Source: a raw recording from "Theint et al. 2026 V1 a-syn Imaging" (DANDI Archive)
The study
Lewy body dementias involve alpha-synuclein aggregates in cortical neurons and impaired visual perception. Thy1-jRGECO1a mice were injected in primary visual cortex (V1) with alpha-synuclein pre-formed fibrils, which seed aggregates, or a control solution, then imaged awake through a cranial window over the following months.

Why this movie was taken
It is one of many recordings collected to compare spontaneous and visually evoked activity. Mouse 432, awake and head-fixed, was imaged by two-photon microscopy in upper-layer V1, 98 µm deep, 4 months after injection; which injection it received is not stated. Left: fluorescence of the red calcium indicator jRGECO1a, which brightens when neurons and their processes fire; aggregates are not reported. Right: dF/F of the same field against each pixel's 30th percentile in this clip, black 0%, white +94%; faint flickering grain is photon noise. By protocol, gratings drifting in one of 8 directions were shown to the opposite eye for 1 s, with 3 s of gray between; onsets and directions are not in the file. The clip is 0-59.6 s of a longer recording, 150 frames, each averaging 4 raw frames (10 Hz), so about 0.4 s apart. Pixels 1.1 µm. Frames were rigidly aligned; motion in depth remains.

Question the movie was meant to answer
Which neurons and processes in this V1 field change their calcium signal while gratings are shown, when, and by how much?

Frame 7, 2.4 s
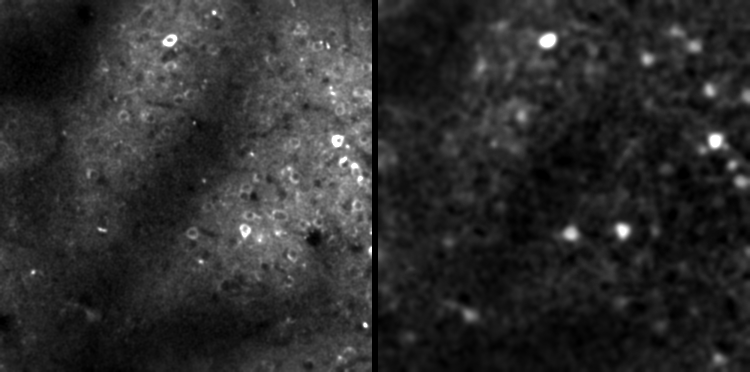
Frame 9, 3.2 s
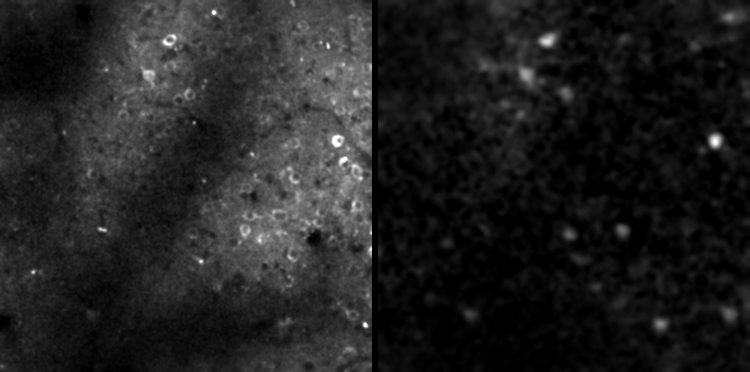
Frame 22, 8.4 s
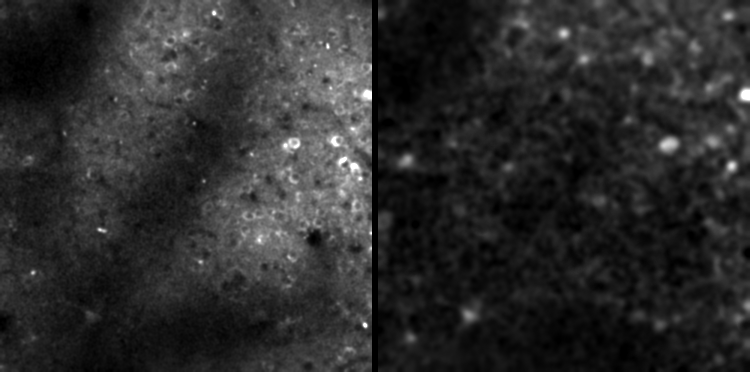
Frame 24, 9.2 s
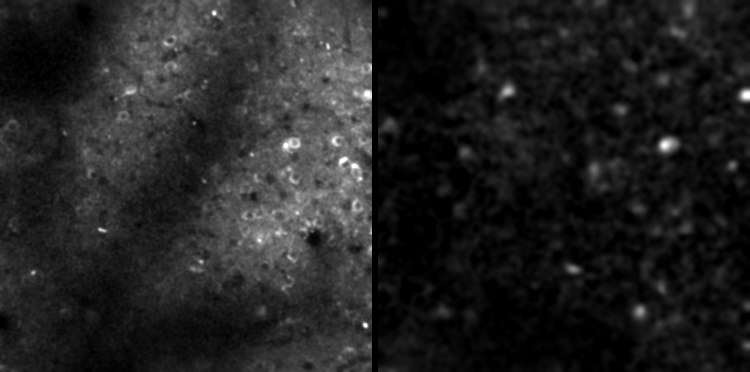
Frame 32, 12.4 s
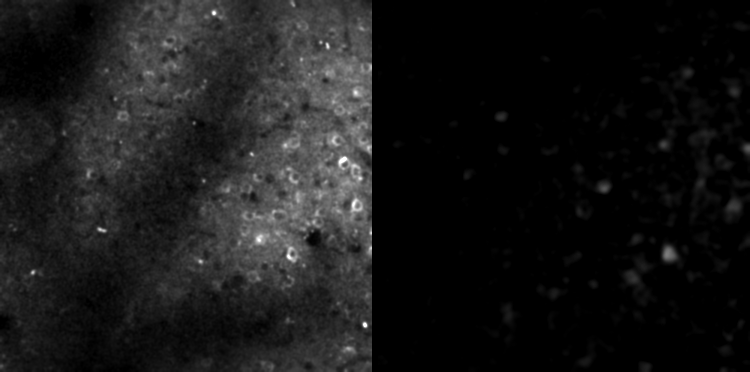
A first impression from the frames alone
The 2.4 s and 18.4 s recruitments reuse several of the same neurons, 16.0 s apart. Note 9 says different cells fired at 18.4 s, but the frames show the upper-edge ring, the right-hand ring neuron, the right-edge cluster and the shadowed lower-left soma raised at both 2.4 and 18.4 s. Sixteen seconds is four 4 s cycles. If directions advanced in 45-degree steps, four steps later would be the opposite direction of the same orientation, which would drive orientation-tuned cells without direction preference; a random order could also repeat by chance. Against a strict 16 s cycle, the upper-edge cell and right-hand neuron are not clearly raised at 34.4 or 50.4 s. A preferred spontaneous ensemble explains the overlap equally well.

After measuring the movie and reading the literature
Two moments share some of the same neurons
In an awake mouse watching moving stripes, 10 of about 22 active spots in the brain image brightened at both 2.4 and 18.4 seconds, more than that pair alone predicts by chance, but the pair does not clearly stand out from all other moments and its cause cannot be told from this one-minute clip.

The first reader saw several V1 neurons active at both 2.4 s and 18.4 s. In part they are there. Of 23 spots active at frames 7-8 and 21 at frames 47-48, ten are shared, about four expected from each cell's activity (p=0.002). Three of the reader's four places hold a cell above threshold both times. But the brightest right-edge cell at 18.4 s is a neighbour silent at 2.4 s, the lower-left soma is marginal the second time, and two bright 2.4 s cells do not return.

The evidence against a special pair is substantial. Measured against every pair of moments in the clip, the overlap is ordinary by normalised overlap (p=0.97) and by count (p=0.29), standing out only by count at a strict threshold (p=0.005). Thinning to spots more than 30 pixels apart leaves three shared against 1.3 expected (p=0.14). Fine structure on the right side dips at frame 7, although frame 8 alone, with normal structure, still shares eight spots against two expected. Most of the excess lies on the right. Averaging four raw frames also hides differences in timing below 0.4 s.

Why 16 s? The stimulus log is missing. Population patterns resemble each other at multiples of 4 s in the main movie and three of four other grating movies, and not in the one black-screen movie; 32 s, eight trials, is usually the strongest. In three other movies the direction order that best explains trial similarity, out of 5,040, is a constant 135-degree step or its mirror. If so, trials 16 s apart show opposite directions. That is inference from 22% of the variance. Similarity at 16 s is not raised in any of five grating movies, and opposite directions are the least alike in two, so orientation drive is not a general explanation.

Does the same set return when the same stimulus returns? It depends on the window. With two frames, no (4 vs 4.8 and 4 vs 4.0); with four frames, partly (10 and 11 vs 5.3, p=0.03 and 0.008), though less than the 15 shared by the two events. The 2.4 s set also overlaps 41.6 and 45.6 s. The pattern suits variable visual responses of readily driven cells with some shared fluctuation, about 50% likely; opposite-direction drive and local motion or neuropil remain open. Cause is untested without stimulus, running, pupil and full-length data.

Recurring ensembles in awake V1 are established (PMC8376248), so nothing new remains beyond one example. The source paper could not be opened; the record does not mention the effect.

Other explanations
1) Opposite drift direction exciting orientation-tuned cells, about 20%. For: a constant 135-degree (mirror 225) step is the best of 5,040 orders across three other movies (R2 0.225, shuffled maximum 0.08), making 16 s later the opposite direction; wide windows show some same-stimulus return; main movie opposite exceeds orthogonal by 0.031, p=0.09. Against: lag-40 similarity is not raised in 5 of 5 grating movies (p 0.27-0.998); opposite is the least similar in 2 of 5. The order is inferred, explains only 22% of variance, is at the 96th percentile for the main movie, and 45-degree steps fit poorly.
2) Local motion in depth or shared neuropil making neighbouring spots rise together, about 20%. For: the de-duplicated overlap is 3 vs 1.3, p=0.14; right-side structure dips at frame 7; 7 of 10 at the strict threshold lie at x>280. Against: ring-shaped rises; frame 8 alone still gives 8 vs 2.0; x<=280 gives 3 vs 0.8, p=0.04.
3) Selection of a good-looking pair, with frequent firers, about 10%. For: all-window search p=0.29/0.97. Against: activity-matched p=0.002; strict count p=0.005.
4) Strict 16 s cycle, under 1%: the upper ring is absent at 34.4 s, and of the ten shared spots only 3 are active at 34.4 s and 3 at 50.4 s, 1.6 expected.

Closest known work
Nearest: PMC8376248 (opened, passages): awake mouse V1 L2/3, ensembles of the same neurons recur in spontaneous and grating-evoked activity. Same: partial recurrence of cell sets. Differs: GCaMP, one direction per mouse, 50 repeats, weeks, formal ensemble detection. Nothing is left as new in the present finding beyond one example in one clip.
PMC4338011 (opened, passages): awake V1 responses to preferred and null directions, DSI about 0.56-0.64; single-cell tuning over many trials.
PMC6181368 (opened, passages): Thy1-jRGECO1a V1 responses to 8 directions, anesthetized; no ensembles.
PMC8643497 (opened, passages): alpha-synuclein fibril seeding and raised whisking-related correlations in S1; different area and stimulus.
PMC11015011, PMC7018721 (abstracts only): stimulus ensembles; sparse variable V1 populations.

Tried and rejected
Withdrawn from my first draft: 'not when the sequence came round again' (window-dependent) and 'no obvious defocus' (right-side structure is low at frame 7). Independent circular shifts as a null for population rhythm are uninformative; the black-screen movie serves as control. Fourier power of summed activity at 4 s is not significant in the main movie (p=0.44) although pattern similarity is periodic. 45-degree steps: rank 4447 of 5040. Main-movie pairs with higher normalised overlap than 7/47 exist at lags 52 and 23. Stimulus-subtracted similarity ranks this pair 8th of 91.
Could processing have made it? Averaging 4 frames (0.4 s) merges firing at slightly different times into 'together'; 3 px smoothing and neighbouring spots inflate counts; a 60 s excerpt gives one repeat per direction. Display dF/F was not used for the counts: I used the left panel. Rigid alignment leaves depth motion.

